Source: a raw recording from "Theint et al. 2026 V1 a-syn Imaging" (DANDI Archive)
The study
Lewy body dementias involve alpha-synuclein aggregates in cortical neurons and impaired visual perception. Thy1-jRGECO1a mice were injected in primary visual cortex (V1) with alpha-synuclein pre-formed fibrils, which seed aggregates, or a control solution, then imaged awake through a cranial window over the following months. The authors ask how the pathology affects spontaneous and visually evoked neuronal activity.

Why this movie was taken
It is one of many recordings, not chosen for what it shows, and may be uneventful. An awake, head-fixed mouse faces a black screen 1 month after injection; the file does not say which injection it got. Two-photon imaging of upper-layer V1 shows jRGECO1a, a red calcium indicator that brightens in neurons and their processes when they fire; it does not report aggregates. Left: fluorescence. Right: dF/F of the same field against each pixel's 30th percentile in the clip, 0% (black) to +74% (white); faint flickering grain is photon noise. Pixels 1.1 µm; 150 frames, 0.4 s apart, 0 to 59.6 s, each averaging four raw frames, so fast events are blurred. This is an excerpt (raw frames 1979-2578 of 3000), rigidly aligned and smoothed. Motion in depth and bleaching are uncorrected; the picture may be rotated or mirrored.

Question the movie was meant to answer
Without a visual stimulus, which neurons in this field change in fluorescence, when, and how often or how synchronously?

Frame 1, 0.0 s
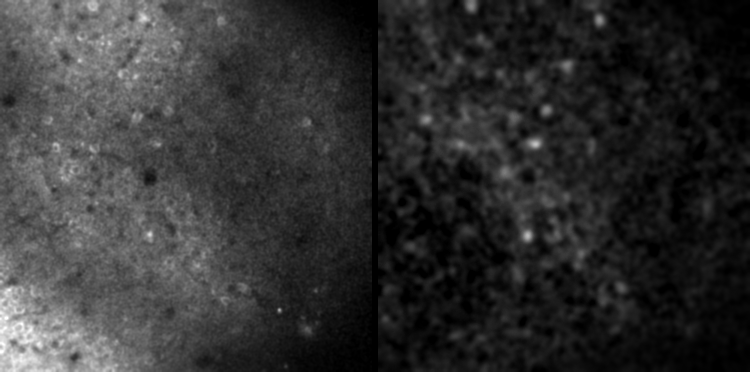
Upper-layer neurons of V1 are at work here in a mouse that is awake but has nothing to look at. Thy1 drives jRGECO1a mainly in glutamatergic pyramidal neurons (PMC6181368). When one fires, calcium enters through voltage-gated channels, binds the sensor and brightens it. In V1 of Thy1-jRGECO1a mice under light anaesthesia the signal halves in about 110-180 ms once firing stops (PMC6181368), so each transient is a slightly slowed trace of firing and can lose most of its height between two 0.4 s frames. Many somata appear as small rings because the sensor is largely kept out of the nucleus. The haze between them is neuropil, the packed dendrites and axons, and the round dark gaps are probably blood vessels cut across or unlabelled cells.

Without a stimulus, V1 activity comes from recurrent cortical circuits, thalamic input and brain state; in other mice, arousal and running strongly modulate it. The recording asks whether these cells fire singly or together, a balance that alpha-synuclein pathology might shift, though this animal's injection is unknown.

At this moment activity is sparse. About half a dozen soma-sized spots stand clearly above baseline, including one isolated cell in the close-up and another near a large dark gap, while most visible somata stay near baseline. The neuropil around the active cells is slightly raised, perhaps from weak shared input. One frame cannot show whether these cells are starting or ending a transient.

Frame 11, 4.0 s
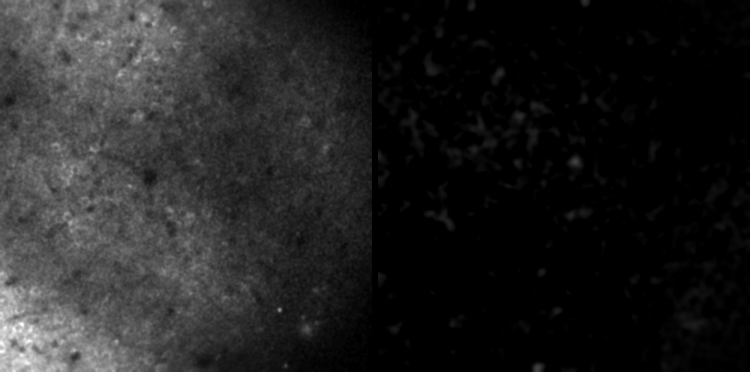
About ten scattered neurons are raised together at 0.4 s, and activity then passes from cell to cell. A soma up from the large dark gap peaks at 0.4 s, and the cell below the gap stays bright to 0.8 s and is back near baseline by 1.2 s. At 0.8 s a different soma gives the strongest transient of the interval, about 80% above its baseline, which is much weaker at 1.2 s and gone by 2.0 s. That fits a brief burst of spikes followed by calcium clearance and unbinding from the sensor. Other somata brighten near 1.2 s and 3.2 s, several of them at once but scattered, so any shared drive recruits only a few cells at a time.

The neuropil follows the number of active somata: it dims across the lower field at 1.6-2.0 s, recovers by 2.8 s, and drops almost everywhere by 4.0 s, when nearly all somata are quiet too. The gap, the vessel-like line and the inactive rings stay as distinct in this low as before, so loss of focus does not explain it. A lull in common synaptic input, in which neurons and the fibres around them fall silent together, is the likelier reading.

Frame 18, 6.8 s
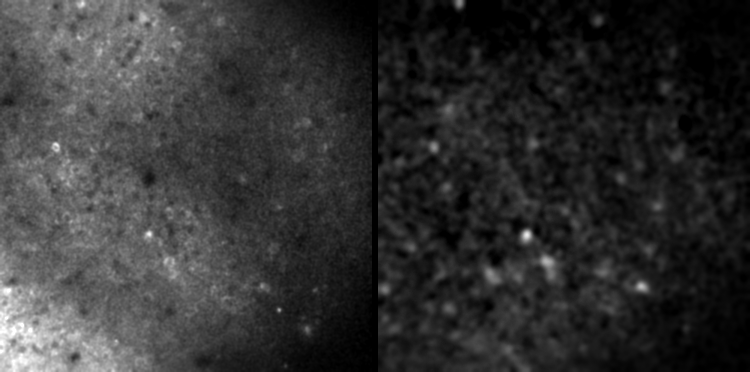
Activity returns cell by cell after the lull at 4.4 s, when almost no soma is above baseline. One neuron toward the dim edge of the field brightens by 4.8 s, stays up through 6.0 s and fades at 6.4 s. That is longer than the earlier brief transients, so it probably kept firing or burst repeatedly. Other somata appear only briefly, including one near the bright corner at 6.0 s. Another, below the large dark gap, emerges at 6.4 s while its surroundings are still dark and strengthens by 6.8 s, when several scattered cells join it.

This partial overlap probably reflects shared input, because the neuropil also rises at 5.6 s, sinks by 6.4 s and rises again at 6.8 s as the other cells join. The dark gap and inactive somata keep their outlines through these swings, so the field-wide rise is more likely a surge in activity of the local fibres than a change of plane. The isolated soma at 6.4 s shows that a single cell can begin to fire before the shared rise.

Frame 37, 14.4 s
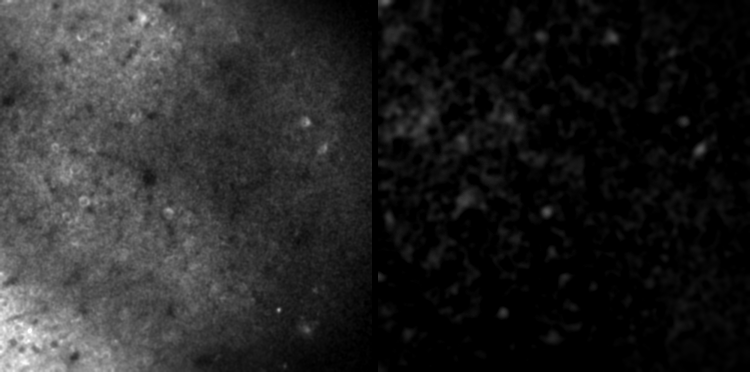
Some of the same neurons become active again while others take turns, and the strongest transient so far comes from a neuron just below the large dark gap. This gap cell rises at 10.4 s, reaches about 120% above its baseline at 10.8 s and is down to about a third of that by 11.2 s, as expected for a burst followed by calcium clearance. It fires strongly again at 14.0 s and is only weakly raised now. Another soma, farther below the gap and active at 6.8 s, is still up at 8.0-8.8 s and brightens again at 12.0 s with the same close neighbour that joined it before. Shared recurrent input could explain this pairing, but two coincidences are too few to establish an ensemble.

A neuron at the border is very strong at 10.0-10.4 s. A neuron up from the gap is active at 10.4 s and more strongly at 13.2 s, when a neighbouring soma matches the gap cell's peak. By 13.6-14.0 s about ten somata are raised in overlapping turns, and by 14.4 s nearly all are quiet.

The neuropil is high at 10.4 s and 13.2-14.0 s, when most cells are active, and low at 8.0 and 14.4 s. With the anatomy equally sharp throughout, this covariation points to waxing and waning common input.

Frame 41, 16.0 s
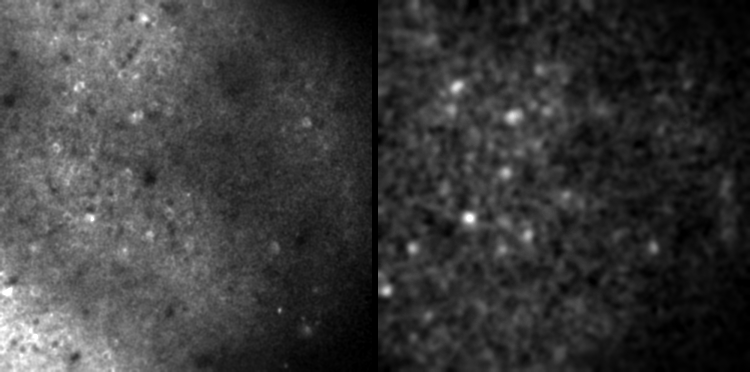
Several neurons switch on within about half a second as the field comes out of a lull. During the lull only isolated cells respond: two well-separated somata at 14.8 s, then one in the dimmer part of the field that stays raised from 15.2 to 16.0 s. At 15.6 s one soma gives a very strong transient, probably a burst of spikes, as the cell beside the large dark gap and another soma brighten. By 16.0 s the first has fallen to about half, the last has fallen away and a different neuron near it is brightest, with others joining. Shared recurrent or arousal-related input could recruit cells in such overlapping turns, but 0.4 s frames cannot resolve their spike order.

The first strong somata fire at 15.6 s while neuropil is only slightly raised, and the neuropil rises broadly at 16.0 s as more cells join. So the shared drive is still building, and the earliest cells are either more excitable or help to start it.

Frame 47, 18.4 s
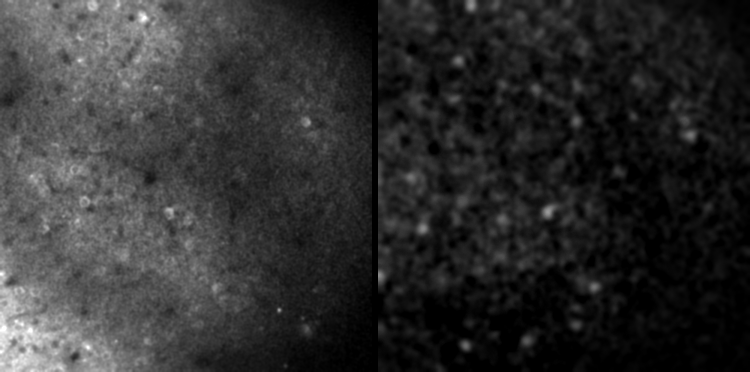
The recruitment seen at 15.6-16.0 s keeps widening into the broadest rise so far, yet the neurons still take part in staggered turns rather than one burst. The cell that was brightest at 16.0 s fades through 16.8 s, while a soma up from the large dark gap is active at 16.4-16.8 s and one in the bright corner peaks at 16.8 s. The cell just below the gap then jumps from near baseline to about 100% at 17.2 s, holds near 90% at 17.6 s, is at about 65% at 18.0 s and is only weakly raised now. This is slower than its fall after 10.8 s, so it probably kept firing for about a second. Another soma, farther below it, peaks at 17.6 s, when roughly a dozen somata are active at once, so their transients overlap without matching.

The neuropil reaches its highest level so far at 16.8-17.2 s, most strongly in the lower field, and then sinks steadily to a low level now. A strong common input that outweighs local differences would produce this: nearly all the neuropil brightens, but only a small fraction of cells reach firing.

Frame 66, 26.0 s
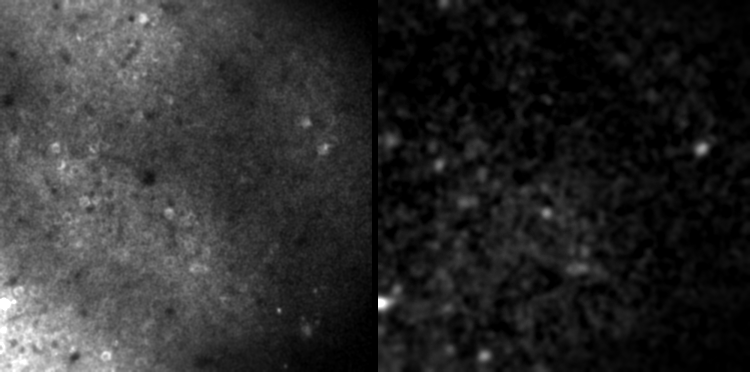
Single neurons keep taking turns, with near-complete lulls between them. A soma well up from the large dark gap is at baseline at 19.6 s, gives the strongest transient of the interval at 20.8 s and is quiet by 22.4 s, as expected for a short burst of spikes. It is the same neuron that fired very strongly at 15.6 s. By 22.4 s several weaker somata below and beside the gap are raised together, a small overlapping group that could share recurrent input.

The lulls at 19.6 and 23.6 s darken neuropil and somata together while the anatomy stays in focus, so the local circuit as a whole is probably quiet then. One neuron toward the dim edge stays visible through both lulls and is strong at 24.8 s, so a cell can fire against the general quiet. It is back down now. Elsewhere, the soma active at 22.4 s has given way to its close neighbour, a cell at the bright corner is very strong, and the gap cell is moderately raised again. Such partial reuse still argues against field-wide firing of somata in synchrony.

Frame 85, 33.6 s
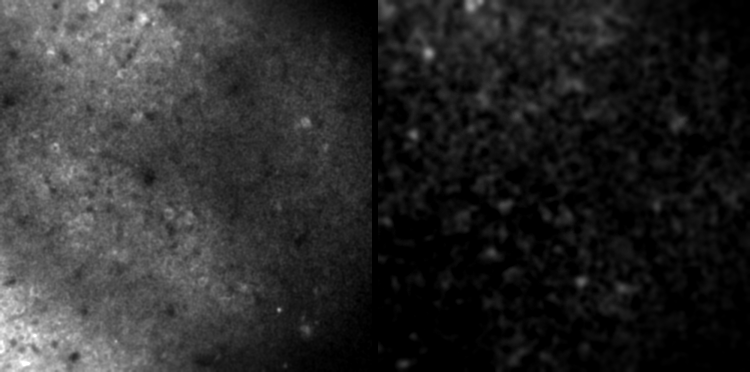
Recruitment widens twice after another lull, each time passing to different neurons instead of becoming one shared burst. At 27.2 s nearly the whole field is low, yet a soma well below the gap cell is clearly raised and strengthens at 27.6 s, probably firing on its own. At 28.0 s about ten scattered somata are raised together, the strongest being the cell beside the gap. By 28.8 s only that cell and a neuron well up from the gap remain strong; these two also switched on together at 15.6 s, which hints at shared input.

At 29.6-30.0 s a second group of about ten is active: the gap cell, a tight cluster to its side, a neuron at the upper border and a strong pair well below. The gap cell is down to about half by 30.4 s. At 31.2 s activity shifts to neighbouring cells toward the dim edge, and the border neuron is very bright again. It was already raised at 28.4 s and still is now, which suggests repeated firing.

Neuropil rises at 28.0-28.8 s and 32.4-32.8 s. It is now low in the lower field but mildly raised above, so input seems to differ between parts of the field.

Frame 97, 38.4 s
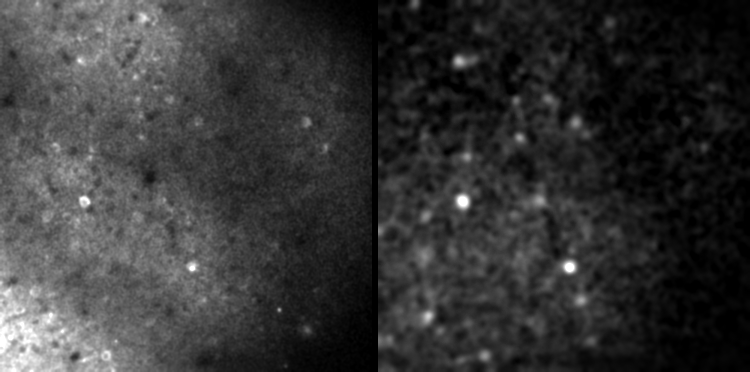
Two well-separated neurons, roughly 140 µm apart, now come up together repeatedly, the clearest partial co-activity since the scattered turn-taking began. First a cell far down the field fires at 34.0 s, and the gap cell fires very strongly at 34.4 s with the soma right beside the gap; both are quiet by 34.8-35.2 s. The upper member of the pair is already raised at 35.2 s, and both peak at 35.6 s, the lower one staying high to 36.0 s while the upper has halved. Both are near baseline at 36.8 s. The lower member then leads, at 37.2 s, the upper joins at 37.6 s, and they are the brightest cells now, probably from renewed bursts. Shared recurrent input could align them, but the changing leader suggests loose coupling, not one driving the other.

The 36.8 s lull darkens nearly all somata and neuropil while the anatomy stays sharp, so the pair pauses along with the local circuit. Their rise at 37.2-37.6 s, over low neuropil, precedes the broad lower-field rise. A neuron toward the dim edge is weakly active through the lull, peaks at 37.6 s and has faded, so recruitment remains selective.

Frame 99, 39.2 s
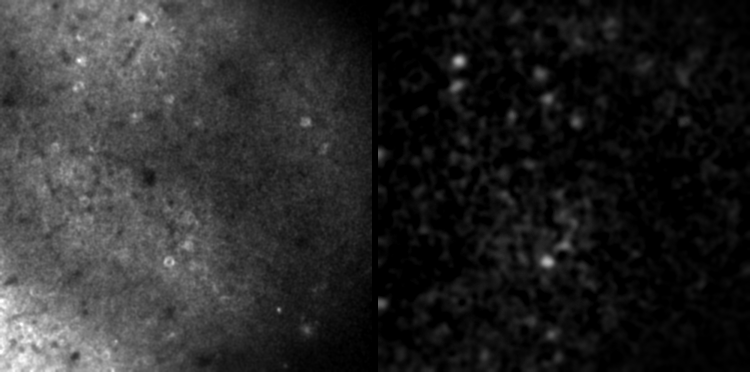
The co-active pair switches off almost together, and the field falls back toward quiet within 0.8 s. The upper partner drops from about 80% to 25% above baseline by 38.8 s and is at baseline now, although its ring-shaped soma can still be faintly made out. The lower partner follows the same course, with about a third left at 38.8 s and none now. With a half-decay of 110-180 ms in this kind of mouse (PMC6181368), losing two thirds in 0.4 s is what calcium clearance gives once firing stops. Their shared end therefore means that both cells stopped firing within about the same frame.

A soma about 25 µm from the lower partner emerges at 38.8 s and is stronger now, with a clear ring outline, while neuropil around it sinks. It is the neuron that fired alone at 27.2-27.6 s, so it is probably firing again. Far above, two neighbouring somata are raised over low neuropil, so the shared lull is incomplete.

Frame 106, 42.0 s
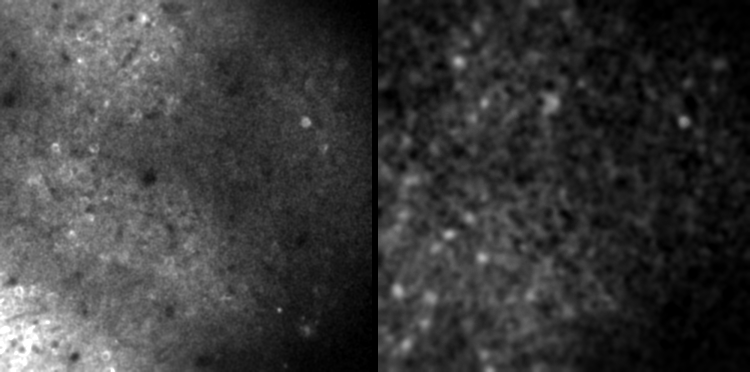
The field moves from a few strong single-cell transients to a broad rise in shared activity. At 39.6 s the soma near the silent lower partner becomes very strong over low neuropil, good evidence of its own firing. Far above, one of the two already raised somata strengthens and a third, next to it, joins abruptly. That near-coincidence between distant cells could reflect shared input. About a third of each strong signal is left at 40.0 s, as calcium clearance predicts after a short burst.

Different neurons then take over. One at the field's side border begins at 40.4 s, is very strong at 40.8 s and partly decayed at 41.2 s, while the lower soma returns weakly with a close neighbour. By 41.6 s these have faded and two other scattered somata are up.

Now neuropil rises within 0.4 s, mostly toward the bright corner, with several weak somata. The dark gap and inactive somata look unchanged, so a surge of common input to many fibres and cells explains this better than a change of plane.

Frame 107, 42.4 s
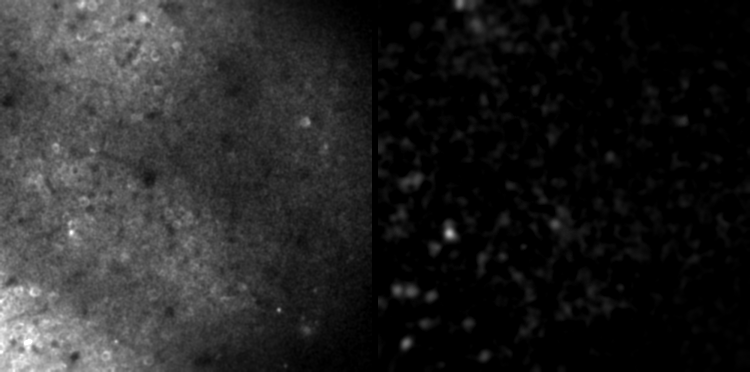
The broad rise collapses within one 0.4 s frame, so the common input that brightened the neuropil seems to have stopped abruptly. Total signal falls by about 13%, and neuropil is back to baseline almost everywhere. A fall this quick is possible because the sensor in this kind of mouse halves in under 0.2 s (PMC6181368). The dark gap, the inactive rings and the fine vessel-like line are at least as sharp as at 42.0 s, so the plane has not visibly moved. The isolated ring-shaped neuron toward the dim edge has dimmed but is still in place. The lull is therefore fair evidence that many fibres and cells fell quiet together.

One neuron between the gap and the bright corner stays up and strengthens against this fall, now with a second bright spot touching it. It is probably still firing, and the added spot may be an active neighbour or process. Near the bright corner, a few somata remain weakly raised and one appears beside another that has dimmed, so a few cells outlast the shared drive.

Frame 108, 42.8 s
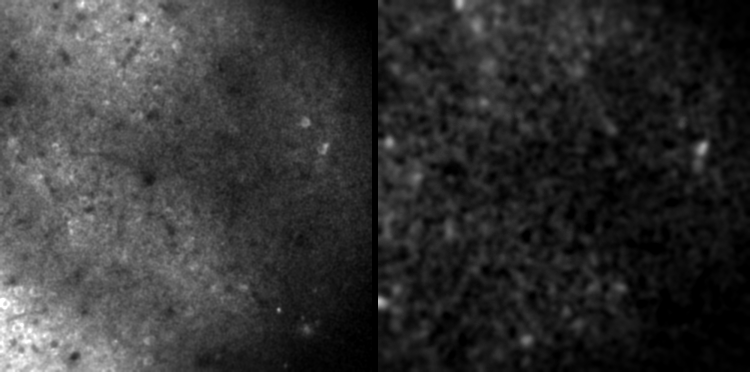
One neuron toward the dim edge switches on while the neuropil partly rebounds, so the quiet at 42.4 s ends with selective firing on top of a weaker return of shared input. This cell was only faint before, although it fired strongly at 37.6 and 40.8 s, and it is now among the strongest in the field, with a weaker extension that may be a process or a touching neighbour. The ring-shaped soma next to it stays near baseline, so a burst of spikes in this one cell is the likely cause.

The neuron between the gap and the bright corner, strongest at 42.4 s, falls almost to baseline, as calcium clearance within one frame allows once firing ends. Near the bright corner, the weakly raised somata are replaced by a different one at the border, and another border cell appears farther up. Neuropil rises broadly but weakly in the same frame, so the returning input seems to recruit a different few cells each time.

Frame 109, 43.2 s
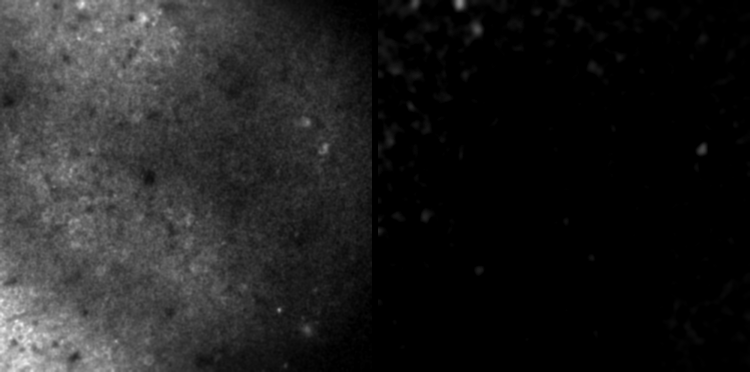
The field drops into another near-complete lull within 0.4 s, the second such collapse in a second, so the shared input that briefly returned at 42.8 s has stopped again. Total signal falls by about 15%, close to the fastest the sensor could follow. The large dark gap, the ring-shaped soma toward the dim edge and the other inactive structures remain recognisable and in place. The fine vessel-like line is fainter, but it varies from frame to frame with the photon noise and does not track the neuropil. A synchronous fall in the activity of local fibres and cells is therefore likelier than brain movement.

Two neighbouring somata near the upper border stay raised against the fall, from continued firing or slow decay. The neuron that switched on at 42.8 s dims but remains above baseline, which fits calcium clearing after its burst. Weak spots below the gap are too faint to call firing.

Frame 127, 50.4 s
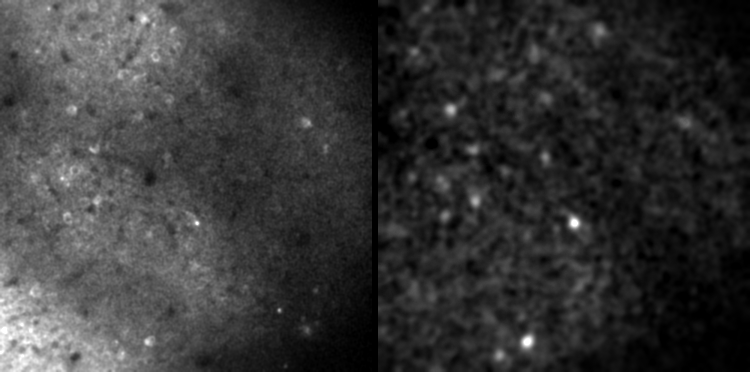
The field recovers from the lull in two steps: a brief, scattered recruitment, then, after about three seconds of the quietest neuropil so far, a broader rise that peaks now. At 44.4 s three widely separated somata are strong, toward the dim edge, at the bright corner and far above it. The corner cell peaks at 44.8 s and is only weakly raised by 45.6 s, fading in place as calcium clearance would predict. The dim-edge cell reappears weakly at 46.8 s, so it probably fired again. Single somata elsewhere fire at 47.2-47.6 s while the neuropil stays low, so lone neurons remain excitable without the shared drive.

Different neurons join the second rise. A soma near the lower border is weakly raised at 48.0 and 49.2 s and very strong now; another, well above the gap, also strengthens from 49.2 s. One to the side fires alone at 50.0 s. Below the gap, a compact spot with a thin streak appears abruptly, perhaps a neuron and its dendrite; it also lit up at 30.8 s. Several weaker somata join as neuropil rises widely, as shared input would produce. The unequal onsets argue against one synchronous burst.

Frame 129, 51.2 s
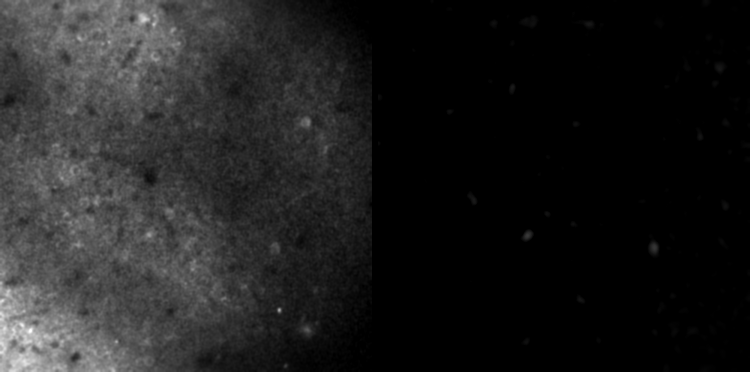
The second rise breaks up in two steps: selective turn-taking first, then a collapse of activity across the field. At 50.8 s the soma near the lower border and the compact spot below the gap are down to about half but still in place, consistent with calcium clearing after firing. Meanwhile a neuron to the side of and below the gap stays strong as a touching neighbour brightens, and a small group of somata above the gap comes up together. These local gains occur while neuropil falls, so new firing is likely, perhaps from shared local input.

By 51.2 s nearly all of these cells and the neuropil are at or below baseline. The dark gap and the inactive somata are as sharp as before, so the circuit has probably gone quiet. Against the darker neuropil a pale soma and a thin process, probably a dendrite, stand out toward the dim edge. The soma was already faintly visible at 50.8 s and is a little brighter now, so it may be starting to fire while the others stop.

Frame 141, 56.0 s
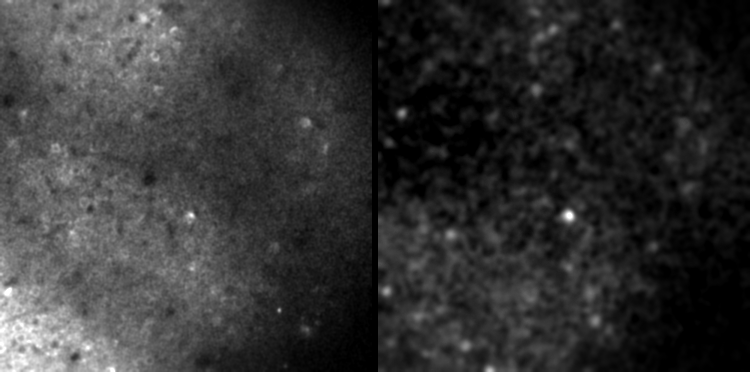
Neurons resume turn-taking through a lull and a brief rebound. The pale soma toward the dim edge, barely raised at 51.2 s, is strong from 52.0 to 52.8 s while neuropil above it stays low, so it is firing. A soma at the bright corner rises from 52.0 s to a very strong transient at 52.4 s, is still raised at 52.8 s and is gone by 53.6 s as a close neighbour comes up. It is the neuron that fired at 44.8 s. A neuron to the side of the gap peaks at 53.6 s and is partly decayed in place at 54.4 s, which fits calcium clearing after a burst; it is the upper member of the pair active at 38 s. Another cell toward the dim edge is strong at 54.0 s.

Neuropil rises at 53.6-54.4 s, mainly in the lower field, and by 55.2 s nearly everything is at baseline, another lull shared by fibres and somata. Now neuropil has rebounded and a different neuron below the gap is by far the strongest. Its gain, about 85%, far exceeds the broad rise, so a burst is likely. Recruitment remains selective even when the shared input returns.

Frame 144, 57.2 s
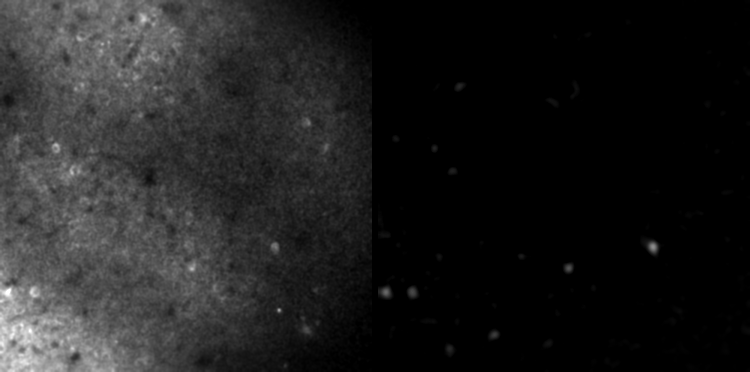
Two neurons fire over several frames as the rebound peaks and then collapses. The bright-corner soma that burst at 52.4 s jumps again at 56.4 s and is the strongest cell at 56.8 s, while a ring-shaped soma toward the dim edge comes up at 56.4 s and stays bright as the neuropil falls, which is good evidence of firing. Their near-coincident onsets could reflect shared input, and the same two cells were active together at 44.4 and 52.4 s, so the pairing may be more than chance. Three somata far above are briefly raised at 56.8 s.

Now the neuropil drops below baseline almost everywhere, as in the earlier lulls of shared activity. The dim-edge neuron remains the brightest cell through this fall. The corner soma is only weakly raised, a loss that clearance can give within one frame if its firing stopped.

The cell below the gap, strongest at 56.0 s, fell to about a third by 56.4 s, which fits a single short burst.

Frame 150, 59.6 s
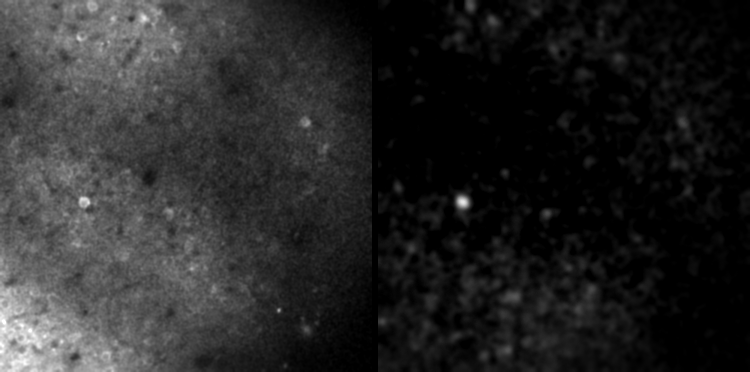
The lull ends with weak, scattered recruitment, and then one neuron fires strongly. The dim-edge cell dims in place at 57.6 s and is back near baseline by 58.0 s, as expected once firing stops and calcium clears. The lower member of the pair active at 38 s stays moderately raised from 57.2 to 58.0 s, and a close neighbour joins it only at 57.6 s.

At 58.8 s neuropil lifts across the lower field with few distinct somata. Shared input could explain it, although outlines are slightly softer in that frame, so a small change of focus may contribute. The pair's upper member, a ring-shaped soma to the side of and below the gap, appears weakly at 59.2 s and is by far the strongest now, this time without its partner. The neuropil around it has not risen further, so a burst is the likely cause.

This last event matches the minute as a whole: somatic firing is sparse and comes in partly overlapping turns, set on a neuropil signal that rises and falls together across the field. Nothing here shows an effect of alpha-synuclein.

